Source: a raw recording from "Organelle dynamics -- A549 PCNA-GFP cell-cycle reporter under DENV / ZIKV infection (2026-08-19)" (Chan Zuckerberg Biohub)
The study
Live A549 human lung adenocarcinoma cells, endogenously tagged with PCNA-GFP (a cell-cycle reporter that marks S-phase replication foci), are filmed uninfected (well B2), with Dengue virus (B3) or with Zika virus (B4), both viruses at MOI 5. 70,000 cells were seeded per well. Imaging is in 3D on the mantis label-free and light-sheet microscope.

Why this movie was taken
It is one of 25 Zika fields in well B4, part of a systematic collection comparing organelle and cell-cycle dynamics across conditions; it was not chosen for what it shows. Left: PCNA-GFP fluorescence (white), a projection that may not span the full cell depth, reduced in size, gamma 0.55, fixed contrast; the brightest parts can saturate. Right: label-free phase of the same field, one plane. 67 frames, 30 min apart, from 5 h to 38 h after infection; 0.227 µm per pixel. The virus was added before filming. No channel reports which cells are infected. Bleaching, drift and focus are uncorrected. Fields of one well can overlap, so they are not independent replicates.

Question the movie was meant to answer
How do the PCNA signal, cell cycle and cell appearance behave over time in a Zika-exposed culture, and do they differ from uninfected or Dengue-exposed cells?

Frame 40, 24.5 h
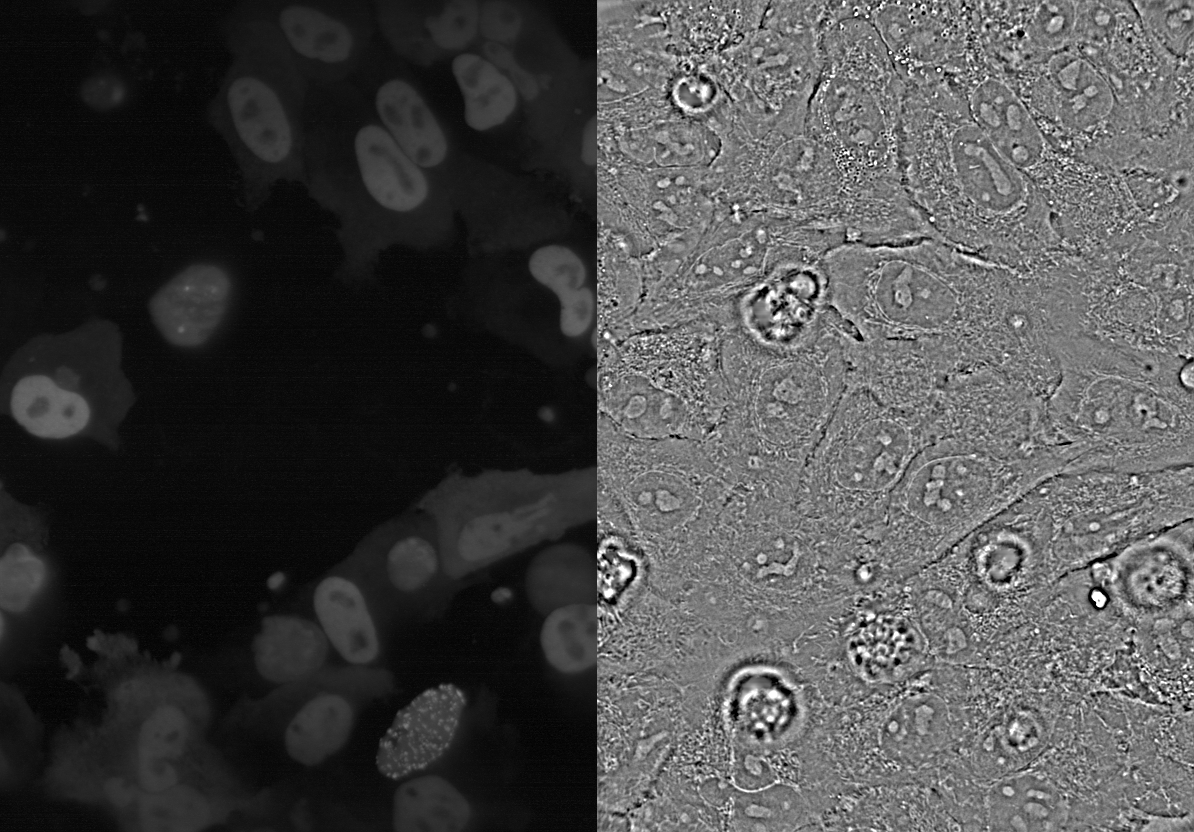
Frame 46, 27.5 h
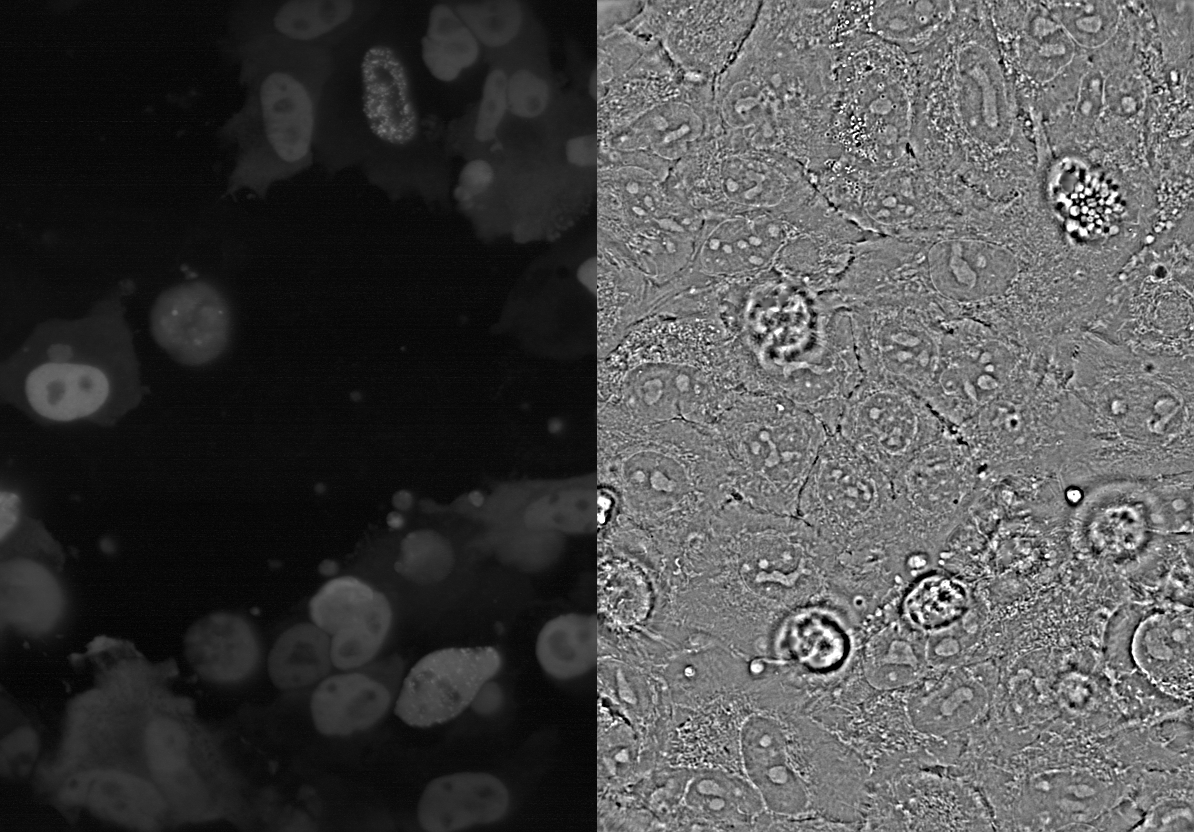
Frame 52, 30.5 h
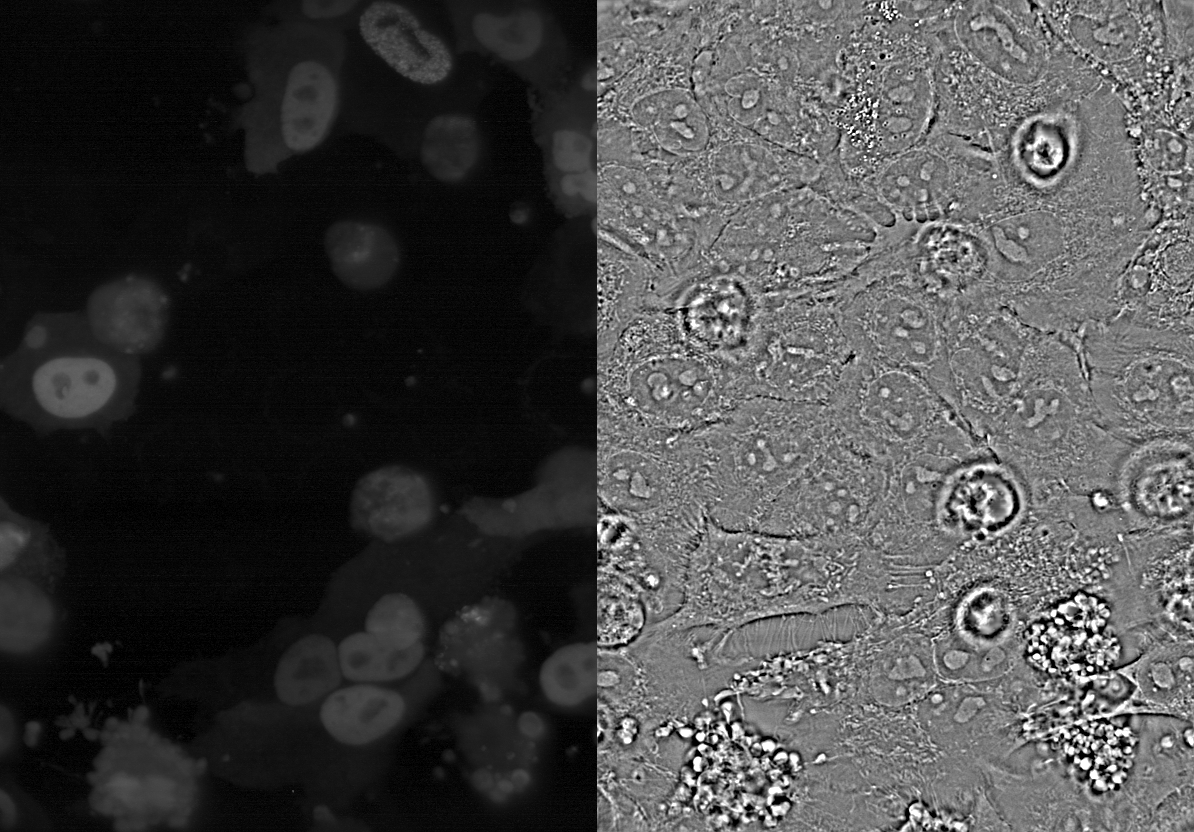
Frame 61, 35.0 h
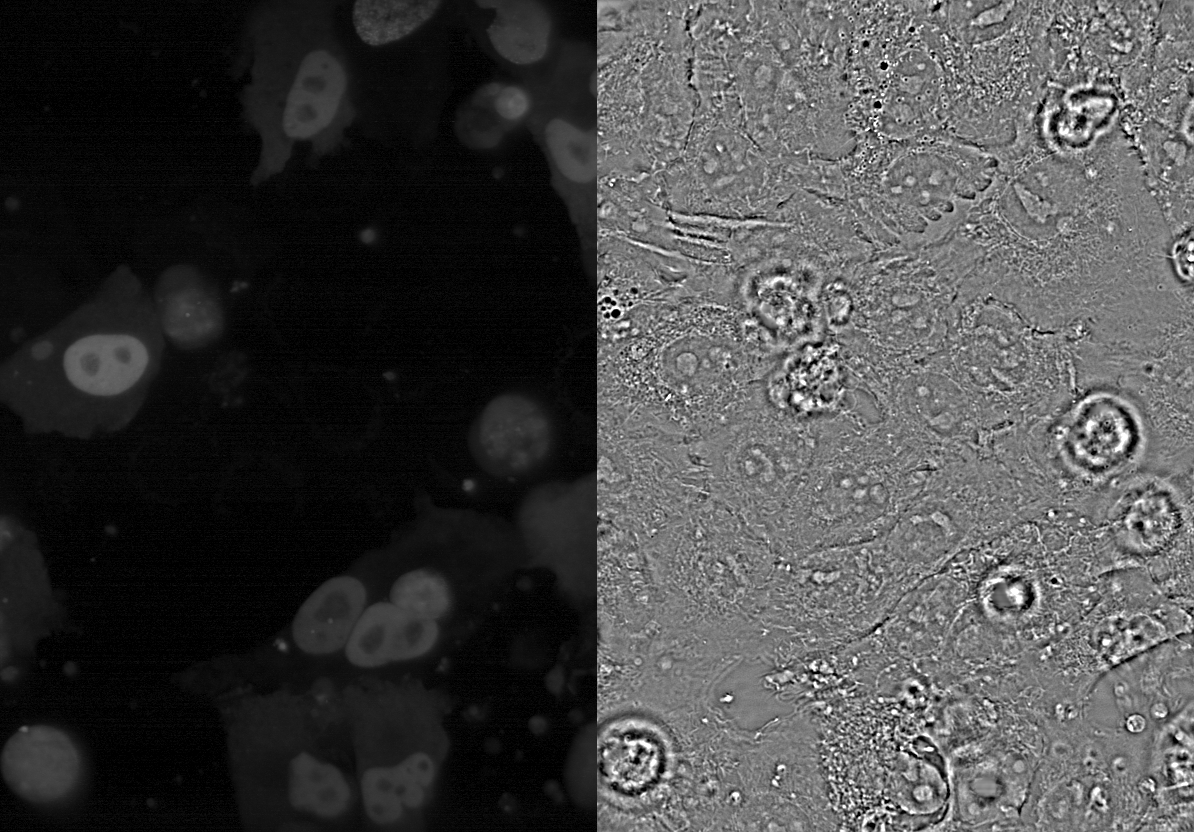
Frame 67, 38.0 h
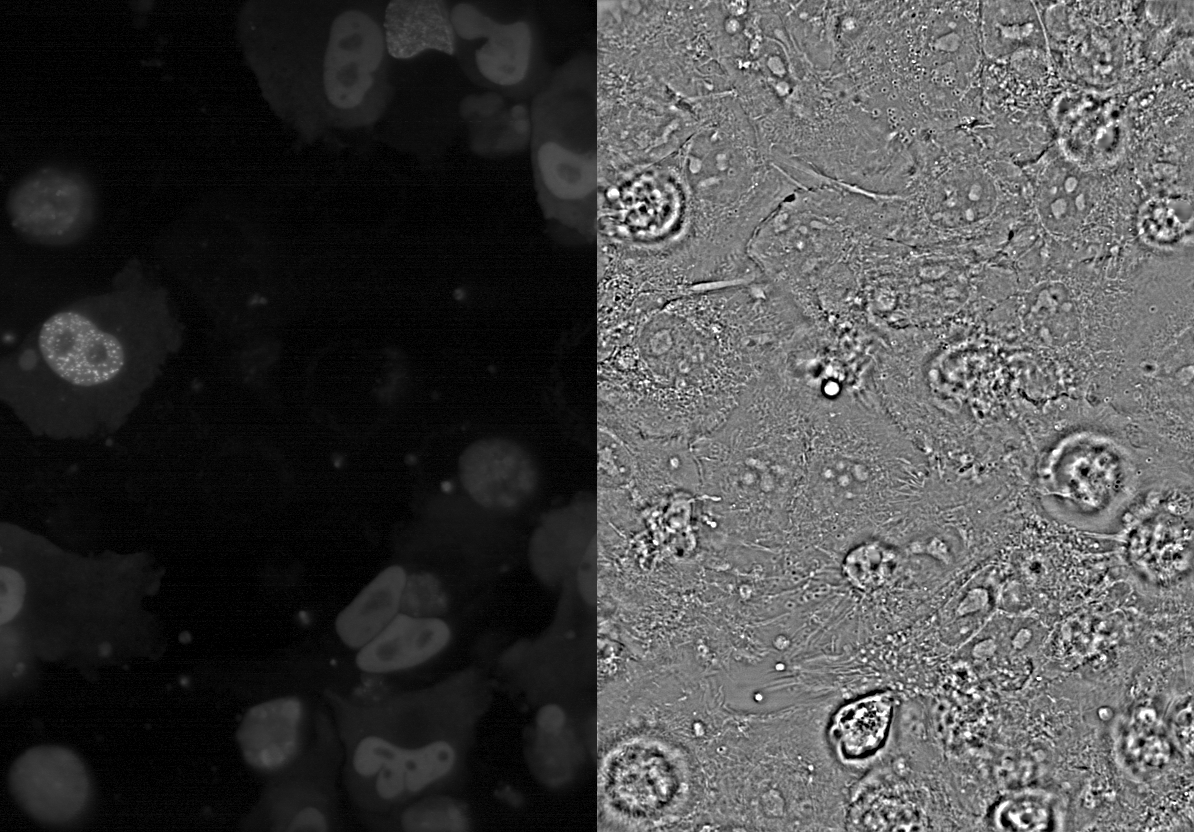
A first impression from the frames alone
A dead body lodges against two living nuclei, then dims and loses its sharp outline: possible engulfment by a neighbour. Seen: a round, smooth PCNA-positive body is separate and refractile in phase at 31-34 h. At 35 h it sits against two intact nuclei. Over 36-38 h it stays in the notch between them while its PCNA signal dims and becomes granular, and its refractile outline is largely lost. The nuclei around it look curved. Inference: a surviving A549 cell may have engulfed and begun digesting an apoptotic neighbour; GFP dims in acidic compartments. This offers an alternative cause for some late nuclear indentation that the notes attribute to ER or viral membranes. It could also carry viral material into a new cell.

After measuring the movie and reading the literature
Dead cell suddenly fades between two living nuclei
One dead cell lost half its glow and its sharp outline within half an hour and came to rest beside two living nuclei; dead cells elsewhere in the dataset fade in the same way without being swallowed, so it more likely burst than was eaten, but this movie cannot decide.

Tests that engulfment needs, first: position in depth, a membrane round the body, and a pH or permeability label. None can be run on this movie. The test that could be run, whether corpses fade like this without being wedged against nuclei, came out against engulfment as the only reading: 2 Dengue corpses lost ring and GFP in one interval, and a third did so slowly, with no sign of uptake.

What is seen is one event. A cell blebbed near two living nuclei at about 23.5-24 h, rounded up, and rode on or beside them as a bright, refractile body until 35.5 h. Between 35.5 and 36 h its linearised GFP fell by 51%, from 0.096 to 0.047, and then slowly to 0.033 at 38 h; its phase contrast fell from 64 to 51 to 40. The touching nuclei did not dim, nothing was saturated, and another corpse in the same frames hardly changed. One frame later the body was about a quarter smaller, and it lay against a shallow notch in the lower nucleus.

Several measurements weaken the first reader's story. The fade is a step, not gradual. The raised texture and perhaps the notch were present before the step. The same body, still bright, had notched the same nucleus reversibly at 29-30 h. After the step it moved 9-20 px relative to the nuclei before moving with them, so co-movement covers only the last hour.

I favour secondary lysis of the corpse (65%), because leakage of soluble protein would lower GFP and refractility together and because unengulfed-looking corpses do the same. Engulfment stays possible (25%): the remnant is in the plane of the nuclei, fits between them and, unlike the Dengue remnants, was smaller rather than swollen. A change of depth or an identity swap takes the remaining 10%. The projection may not span the cells and the phase is one plane, so a body shifting in depth could in principle produce part of this.

A similar step occurs once beside a nucleus in Zika 0091. Uninfected movies have too few corpses to compare. There is no source paper. The nearest paper opened shows live fibroblasts engulfing dead peers (PMC6796833); airway epithelial uptake, GFP quenching in phagosomes and crescent host nuclei are also known. Nothing demonstrated here is new. The claims about nuclear indentation in general and about viral transfer are untested, and my attempt at the former failed on segmentation.

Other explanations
1. Engulfment by a living neighbour, with quenching or digestion: about 25%. For: remnant lies in the same phase plane as the nuclei, fits between them, and moves with them over the last hour; eGFP (pKa about 6) is quenched in phagosomes. Against: no membrane, pH or z data; the notch appears with the bright body on top at 29-30 h and reverses; the body still moved 9-20 px relative to the nuclei after the step; corpses fade likewise without it. Engulfment followed by lysis inside is possible.
2. Change of depth relative to the phase plane or the projected slab: about 5%. The projection may not span the cell, so a body leaving the slab would dim and a body leaving the phase plane would lose its ring. Against: it stays visible between undimmed nuclei. Not excluded without the z-stack.
3. Identity swap in the 30-min gap: about 5%. No displaced bright body is seen nearby in frame 63.
4. Bleaching, saturation, display scaling, global focus: excluded.
5. Entosis (live-cell invasion): very unlikely; the body was blebbing hours earlier, and A549 was negative for entotic engulfment (PMC6076230).

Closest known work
Nearest opened: PMC6796833, live NIH3T3 cells engulf apoptotic, and more efficiently necroptotic and pyroptotic, peers. Same: dead cells taken up by non-professional peers. Differs: fibroblasts, induced death, no virus, and uptake was assayed; here it is not shown.
PMC7448217 (opened): primary airway epithelial cells engulf apoptotic cells. Differs: no virus, no single-corpse timing or nuclear shape in the passages read.
PMC11024195 (opened): mCherry-eGFP corpse probe, eGFP quenched on acidification. Differs: has the acid-stable second colour missing here.
PMC6076230 (opened): 'moon-shaped' host nucleus among its cell-in-cell criteria; A549 negative for entotic engulfment. Differs: live cells.
PMC10907354 (opened): review; crescent host nucleus in entosis.
PMC13288479 (abstract only): Zika replication vesicles cluster on one side of the nucleus in A549; the competing account of late nuclear indentation.
PMC4922577 (abstract only): corpse processing by Drosophila epithelial cells.
Left as new: nothing demonstrated; only the untested idea that some late notches in Zika-exposed A549 face an engulfed corpse.

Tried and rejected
A detector based on track endings missed the known event and was dropped. A second recovered it; of the 29 hits I viewed, the main event, one in Zika 0091 and one slow fade in Dengue were relevant, and the rest were mainly moving, blebbing or dividing cells. A frame-to-frame ratio test over 1,158 links gave 22 falls below 0.6, 11 with ring loss; by eye these include 2 distinct same-body events, both Dengue, and the rest are mostly identity errors. It missed the main event, so it gives examples, not a rate. Automatic traces of the target and of two other bodies jumped and were not used. Late nuclear solidity across movies is unreliable because touching nuclei merge; uninfected nuclei also became less convex, so it gives no support for inclusions as a general cause.

